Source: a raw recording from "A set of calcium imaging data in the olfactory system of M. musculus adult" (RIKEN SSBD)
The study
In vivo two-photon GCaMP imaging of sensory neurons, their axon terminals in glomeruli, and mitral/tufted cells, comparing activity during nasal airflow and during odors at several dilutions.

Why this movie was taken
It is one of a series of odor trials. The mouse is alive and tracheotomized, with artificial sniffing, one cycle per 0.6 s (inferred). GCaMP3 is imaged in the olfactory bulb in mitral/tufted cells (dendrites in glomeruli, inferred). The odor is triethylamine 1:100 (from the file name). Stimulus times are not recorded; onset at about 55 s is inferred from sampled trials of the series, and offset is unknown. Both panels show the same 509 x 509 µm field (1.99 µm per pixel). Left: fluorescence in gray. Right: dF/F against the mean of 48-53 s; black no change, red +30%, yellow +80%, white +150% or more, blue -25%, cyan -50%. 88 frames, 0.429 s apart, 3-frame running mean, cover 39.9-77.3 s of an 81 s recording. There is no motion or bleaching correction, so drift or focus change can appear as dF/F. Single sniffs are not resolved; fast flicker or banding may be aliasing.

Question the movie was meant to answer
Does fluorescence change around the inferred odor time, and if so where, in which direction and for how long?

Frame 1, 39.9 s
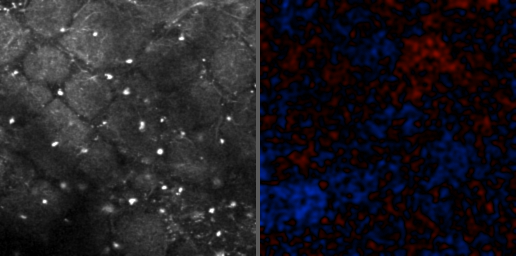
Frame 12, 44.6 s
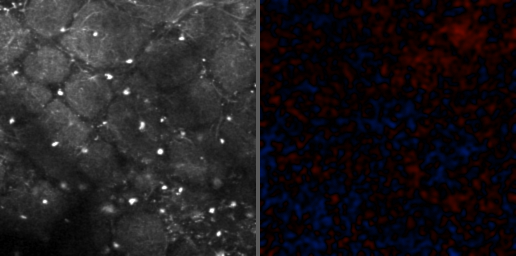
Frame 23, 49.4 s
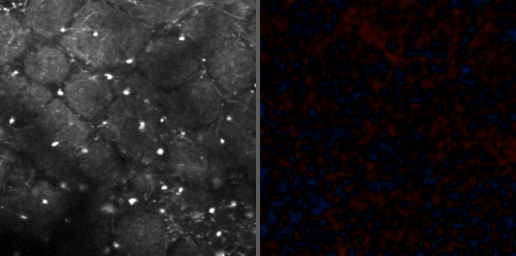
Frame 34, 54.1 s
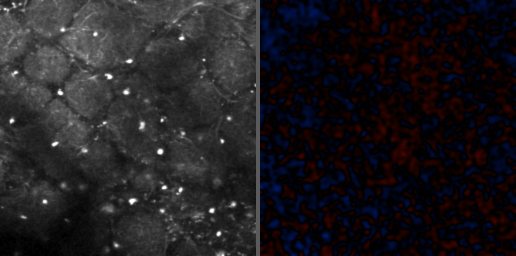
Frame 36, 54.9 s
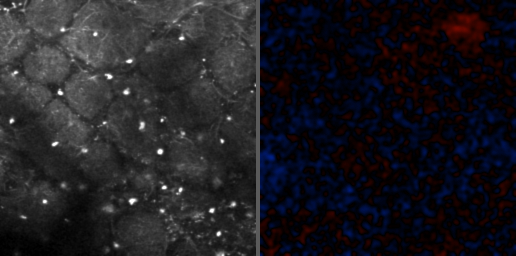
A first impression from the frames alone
Several glomeruli that waver before odor are the ones that later fall below reference. Seen: before odor, the clearest patch-sized fluctuations include the later-suppressed dim upper glomerulus (raised at 39.9-43.8 s), the site of the older low glomerulus (slightly low at 39.9 and 41.6 s), and dim neuropil that is low at 39.9 s and raised at 40.8 s. The same places dip during odor: the older low glomerulus from 55.4 s, the dim upper one by about 60-63 s, and part of the dim neuropil by about 64 s. The notes treat the wavering only as background. Established: airflow alone activates many glomeruli. Inference: these may be airflow-driven channels whose tonic drive the odor reduces, making the dips loss of mechanical or spontaneous input rather than only new inhibition. The compact suppressed glomerulus did not waver obviously, and dim neuropil inflates both percentages.

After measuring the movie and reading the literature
Some glomeruli dimmed by odor followed airflow first
In one field filmed three times, three of the four patches of the mouse smell center that dimmed most clearly during an odor had flickered in time with the artificial sniffing beforehand, and they lost part of that flicker as they dimmed; why is untested.

What could not be tested comes first: airflow was never stopped in these files, sensory axons were not imaged, and all three trials show one field. The cause of the dips is therefore open.

Mitral and tufted cells can be active when only air moves through the nose. The first reader saw patches waver before triethylamine and asked whether the same patches later dim because they lose that drive.

The waver is real (split-half test), but its raw size does not predict the dip: rho is about zero in three of three trials, and the strongest waverer is excited by odor. The dim neuropil wavers strongly and does not dip on average. The title overreaches.

The idea behind it fares better. Sniffing every 0.6 s, photographed every 0.43 s, should appear as a false 0.659 Hz rhythm. It does, at 0.655-0.665 Hz, in six regions in three of three trials, and not in the image shift. Its phase runs down the image at -1.07 degrees per row, near the -1.01 expected of a 0.6 s clock; a seventh region is about 94 degrees off. Three-frame averaging does not create the peak.

Of four glomeruli that fall below reference, three follow airflow before odor: the older low, central and dim upper ones. By hand-drawn region this enrichment is weak (3 of 4 against 4 of 17, p = 0.09). Shifted masks give p = 0.03, 0.056 and 0.001; automatic parcels give 2/3, 2/2 and 3/4 against 4/22, 6/37 and 9/47.

During odor the rhythm falls in these three, in all three trials: about fourfold in the older low one, threefold in the central one, less in the dim upper one. A steady injected rhythm survives a similar dip, so the analysis did not make the fall. The dim neuropil keeps its rhythm, so the air was probably still flowing.

It is not a general rule. The compact glomerulus dips with little rhythm and no loss of it. Three airflow-coupled regions are excited, and only 21-30% of airflow-coupled pixels outside the dim neuropil are suppressed. The dim upper glomerulus falls further after odor. Level and rhythm covary after odor, but not securely in one of three trials.

Inhibition in the bulb would also erase the rhythm. Published suppression of mitral/tufted glomeruli vanished under glutamate receptor block (PMC8578712), which favors that origin without testing it here.

Airflow locking and odor inhibition are both known; the nearest paper opened is PMC7378796. What remains new is comparing them in the same glomeruli. The likely source, Iwata and colleagues 2017 (inferred), could not be read and may contain it.

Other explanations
1. Inhibition of mitral/tufted output in the bulb, visible only where there is ongoing activity (about 60% as main mechanism, untested here). For: PMC8578712 reports suppressive M/T responses persisting under GABA-B block and gone under APV+NBQX. It would also erase the rhythm.
2. Reduced sensory neuron drive: receptor inhibition or adaptation of the airflow response (about 30%, untested). OL and CT lose rhythm while DN keeps it, which fits but does not distinguish it from 1.
3. Dim-tissue percentage or photon noise (about 3%). Against: split-half test; amplitude unrelated to F (rho 0.05-0.11).
4. Motion or pulsation as source of the rhythm (about 5%). Against: no peak in shift, bounded ROIs, row phase. Axial motion was not measured directly. Slow drift probably contributes to post-odor levels.
5. Chance enrichment in few glomeruli (about 20%): hand-ROI p is 0.09-0.12.

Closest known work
Nearest opened: PMC7378796 (passages): baseline sniff-locking without odor in OSNs and M/T cells, and odor inhibition; uses locking to sort cell types. Left as new: the same glomeruli compared for airflow locking and odor dip, in one field. 
PMC3027679 (passages): tracheotomized rats; deodorized airflow drives mitral cells; no glomerular imaging. 
PMC8578712 (passages): suppressed M/T glomeruli, presumed inhibition of ongoing spiking, abolished by APV+NBQX; no comparison with airflow locking in the passages read. 
PMC6597857 (passages): detecting suppression depends on baseline activity; clean-air responses rare. 
PMC13116878 (passages): glomerulus-specific basal activity, partly airflow-driven. 
PMC7335155 (passages): OSN mixture antagonism; not airflow. 
Iwata 2017 and Inagaki 2020: cited only, not opened.

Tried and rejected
Raw SD as predictor: none. It correlates with post-odor undershoot (tile rho -0.27 to -0.31), but drift is present then, so not relied on. Sniff amplitude vs late dF/F as a monotonic rule: none. Dim-F explanation: rejected. In-plane motion as source of the rhythm: not supported. A true 0.66 Hz rhythm: rejected by row phase (R 0.09). Spectrum divided by filter gain near its null: discarded as unstable. 
Could processing make it? White noise through the 3-frame mean gives less amplitude at 0.659 than at 0.54 Hz (0.07 vs 0.12), so the averaging does not create the peak; it attenuates it about fivefold. An injected constant 0.6 s rhythm is recovered as 0.98 before and 0.97 after a 9% dip (5-95%: 0.90-1.05), so the dip and detrending do not create the fall. The 48-53 s reference only rescales each pixel. Cutting the file at 39.9 s hides any earlier airflow onset. Axial motion is not testable in one plane.

